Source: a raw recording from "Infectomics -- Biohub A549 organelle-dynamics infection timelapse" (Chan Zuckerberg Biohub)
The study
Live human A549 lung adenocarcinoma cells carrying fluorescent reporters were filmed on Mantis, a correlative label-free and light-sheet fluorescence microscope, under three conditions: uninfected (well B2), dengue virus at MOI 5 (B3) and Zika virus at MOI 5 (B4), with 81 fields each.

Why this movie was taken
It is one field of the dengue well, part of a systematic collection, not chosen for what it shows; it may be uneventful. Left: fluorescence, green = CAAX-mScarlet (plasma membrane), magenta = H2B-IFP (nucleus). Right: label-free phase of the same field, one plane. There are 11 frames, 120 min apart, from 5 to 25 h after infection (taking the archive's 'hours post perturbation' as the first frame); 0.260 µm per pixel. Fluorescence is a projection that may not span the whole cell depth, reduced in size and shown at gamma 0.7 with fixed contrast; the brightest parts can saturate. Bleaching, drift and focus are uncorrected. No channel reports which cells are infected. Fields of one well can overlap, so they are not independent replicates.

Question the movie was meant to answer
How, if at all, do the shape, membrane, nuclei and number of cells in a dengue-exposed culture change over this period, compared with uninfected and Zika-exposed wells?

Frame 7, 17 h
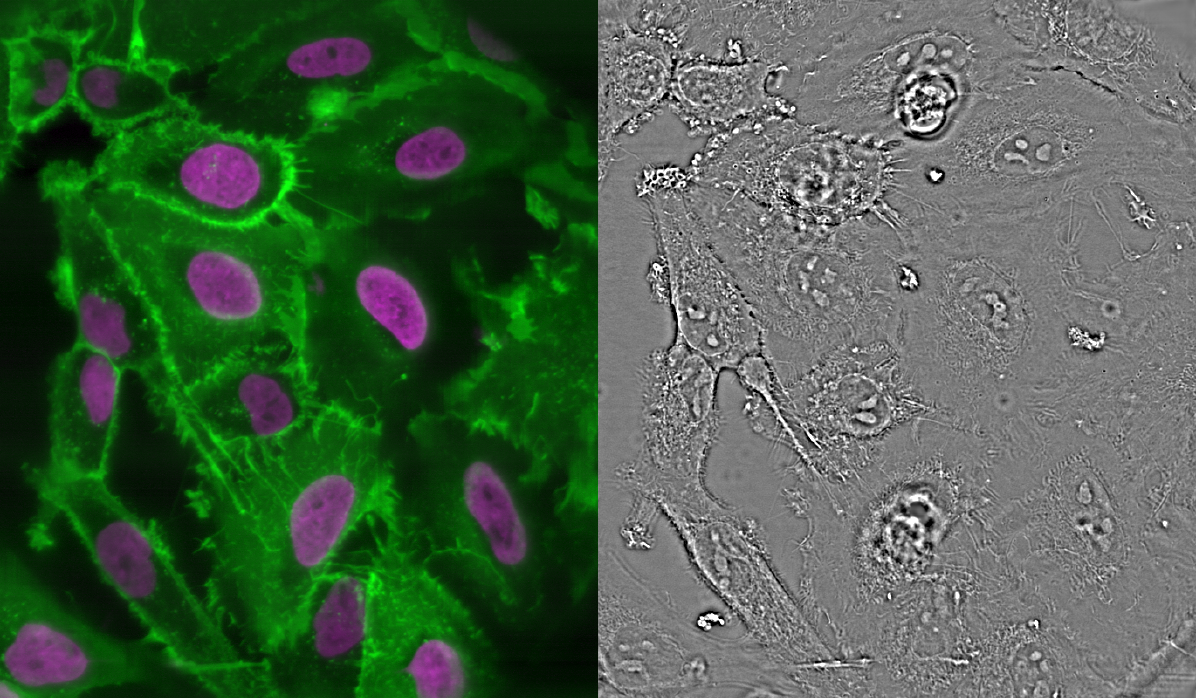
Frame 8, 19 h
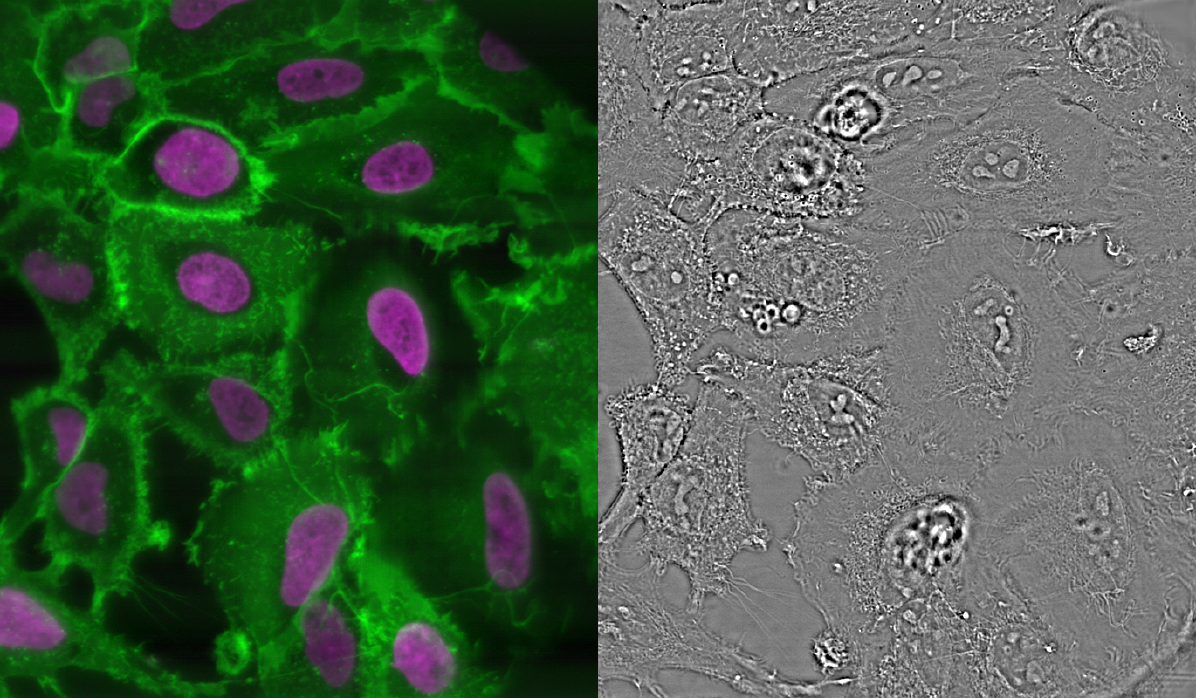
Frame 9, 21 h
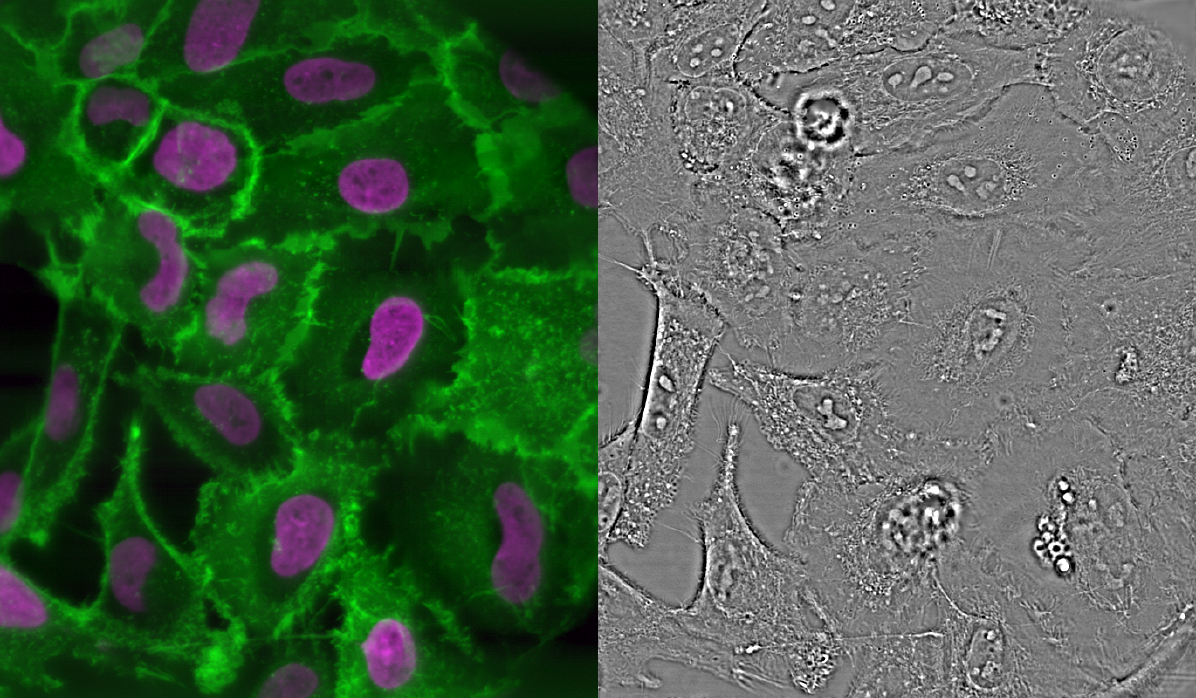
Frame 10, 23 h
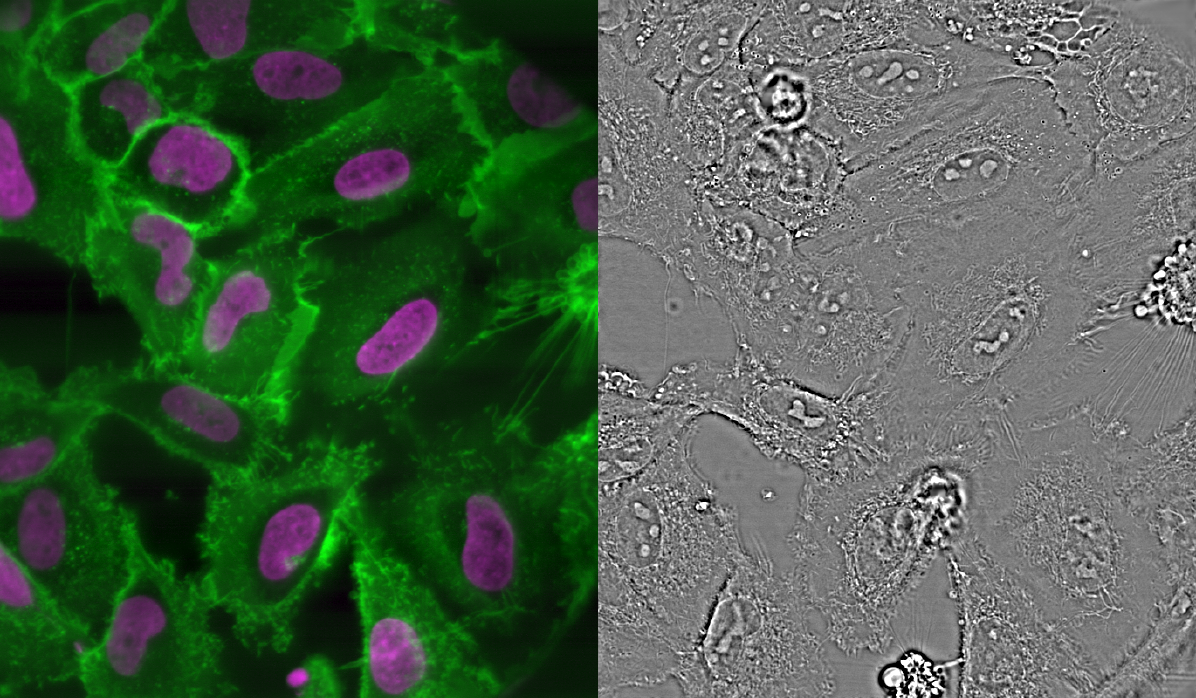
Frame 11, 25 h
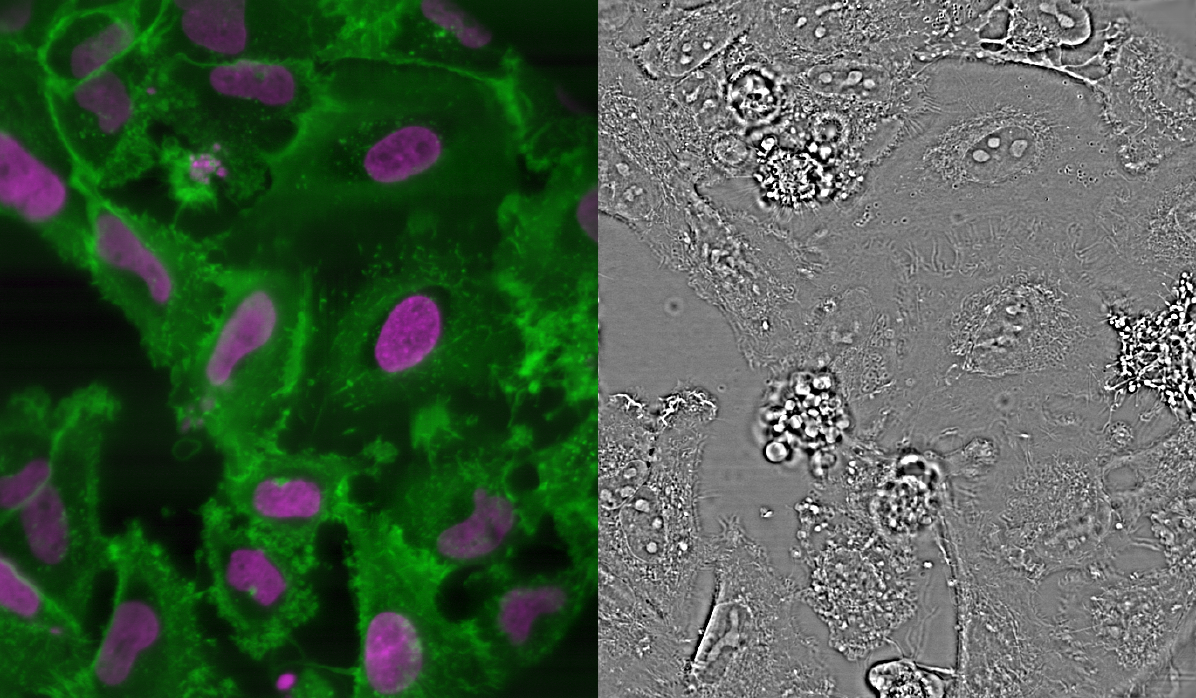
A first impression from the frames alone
Probable daughter nuclei remain strongly bent, with more H2B than expected. Seen: paired, back-to-back curved nuclei appear by 21 h, one is more contorted at 23 h, and both have partly straightened at 25 h. The notes measured each as about the mother's projected area, and their summed H2B at about 1.7 times hers. Established: daughter nuclei can re-form curved around spindle poles. Inference: slow reshaping may follow mitosis, but the excess H2B could also mean a mother sampled incompletely in depth, a hidden polyploid nucleus, or an arriving cell. The notes report that uninfected daughters rounded within about two hours, so slower recovery deserves a count.

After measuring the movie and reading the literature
Newly divided cell's nuclei stay bent for hours
In one dengue-exposed field a cell very probably divided and both new nuclei were still bent about four hours later, longer than in the three uninfected divisions that could be followed clearly, but one division without an infection marker cannot tie this to the virus.

This rests on one division, not imaged in mitosis, in a field with no infection marker. A smooth oval nucleus is replaced between 19 and 21 h by two curved nuclei back to back, with a membrane boundary between their cells. The curvature is real: solidity falls from 0.98 to 0.76 and 0.85, is 0.78 and 0.87 at 23 h, and 0.87 and 0.88 at 25 h, and holds at three thresholds. At 21 h both nuclei are dented on the side away from the sister, where a spindle pole would have been. Division is the best reading. The dim neighbour is an unlikely source: it had less than half the H2B of the left bent nucleus, and a nucleus of its brightness is still nearby.

The excess H2B is weaker than stated. The daughters sum to 1.62 times the mother's last frame, but the mother had just dimmed; against earlier frames the ratio is 1.14 to 1.39, uncorrected for bleaching. Projected H2B is not conserved in other divisions (0.69 to 1.41), so incomplete depth sampling could produce it. Against this, 1.62 is the highest first-frame value, and the daughters are unusually large.

Bent newborn nuclei are not special to dengue. At the first frame after division, 2 of 5 mock divisions have a sister below 0.90, including a pair following a mock metaphase, versus 2 of 3 in this field. Persistence is different, and went against my first, wholly ordinary reading: none of 6 daughters from 3 clearly followed mock divisions was below 0.90 later, versus both daughters here. One ambiguous mock pair may have recovered slowly, and 1 of 2 Zika daughters became more bent, reaching 0.81. One against three divisions establishes nothing. The local excess of low-solidity nuclei is mainly this pair counted three times, and the second dengue field has none in 11. Nuclei also bend in interphase: one mock nucleus stayed kidney-shaped or notched through most of 20 h.

The nearest known result is bending of new nuclei around the poles after Aurora A inhibition (PMC12669695); other faults at mitotic exit give lobed nuclei (PMC4350100). Zika disturbs mitosis in neural progenitors (PMC5180086). I found no report of slow daughter reshaping under dengue in a limited search, and the record has no paper. What is seen is one bent pair lasting about four hours. Its cause, and any role for the virus, are untested. A count of followed divisions per well, with finer timing, full depth and an infection marker, would settle it.

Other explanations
1. Arriving cell plus reshaped original nucleus (~8%). For: 2 h gaps, large daughters, H2B excess; a dim nucleus lay to the left at 19 h. Against: that nucleus had mean 0.133, total 23, versus 0.224 and 50 for the left bent one, and a matching dim nucleus (0.124, 18) is at (62,404) at 21 h. An entrant from elsewhere in 2 h is not strictly excluded.
2. Higher-ploidy mother or hidden second nucleus (~7%). For: ratio 1.62, large daughters. Against: one smooth oval of 227-272 µm², near the field median (204-246 in 11-19 h); ratio 1.14-1.39 of earlier frames. Ploidy not measurable here.
3. Dengue-slowed recovery (~10%). For: 2 of 2 daughters persistently bent versus 0 of 6 mock; 4 of 6 daughters bent at first frame versus 2 of 10 mock; solidity <0.90 in 10/41 nuclei at 21-25 h here versus 7/126 mock. Against: 6 of those 10 are this pair counted three times; 0/11 in the other dengue field; one division, one field, no infection marker.
4. Indentation by neighbours or the dying cell above (~15%, not exclusive). For: crowded position; a mock nucleus was kidney-shaped or notched through most of 20 h with no division seen. Against: symmetric back-to-back dents at 21 h.
5. Faulty mitotic exit, as after Aurora A inhibition (~5%): untestable here.

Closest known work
Nearest: PMC12669695 (opened, passages): in HeLa and other lines, Aurora A inhibition keeps NuMA at poles and new nuclei bend around the poles in telophase and early G1. Same: paired daughters dented on the pole side. Differs: drug or depletion, followed against anaphase, no virus, no A549. Left as new: only that one such pair was seen in a dengue-exposed A549 field, lasting about 4 h.
PMC4350100 (opened, passages): YB-1 knockdown gives lobulated G1 nuclei through misplaced microtubules. Differs: knockdown.
PMC13672370 (opened, passages): slippage-derived tetraploid nuclei deform through microtubules; G2 and G1 solidity compared with normal division. Differs: no segregation.
PMC5180086 (opened, passages): Zika raises abnormal mitoses in H2B-labelled neural progenitors. Differs: multipolarity, laggards and micronuclei, not bent daughters.
PMC10766649 (opened, passages): SUN2 supports flavivirus replication through cytoskeletal remodelling, including A549; passages read do not report daughter shape.
PMC7072206 (abstract only): excess TPX2 impairs nuclear reformation.

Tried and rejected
Arrival of the dim left neighbour (brightness and bookkeeping do not fit). Duplicate frames and threshold choice as causes. Phase registration gave jumping, unreliable shifts and was not used. The field-wide excess of low-solidity nuclei (10/41) is mostly one pair repeated. Touching mock nuclei were split by watershed; the cut can hide concavity on the facing side, though not on the pole side. The mock pair of B_2_002002 after 7 h (0.82/0.90, then 0.93/0.93, split 0.89/0.92, 0.93/0.96) could not be tracked unambiguously from 7 to 9 h, so is left out of the persistence count. A mock division with a nuclear bridge or micronucleus (B_2_001008, top) was left out of the counts because its daughters could not be separated or identified reliably.

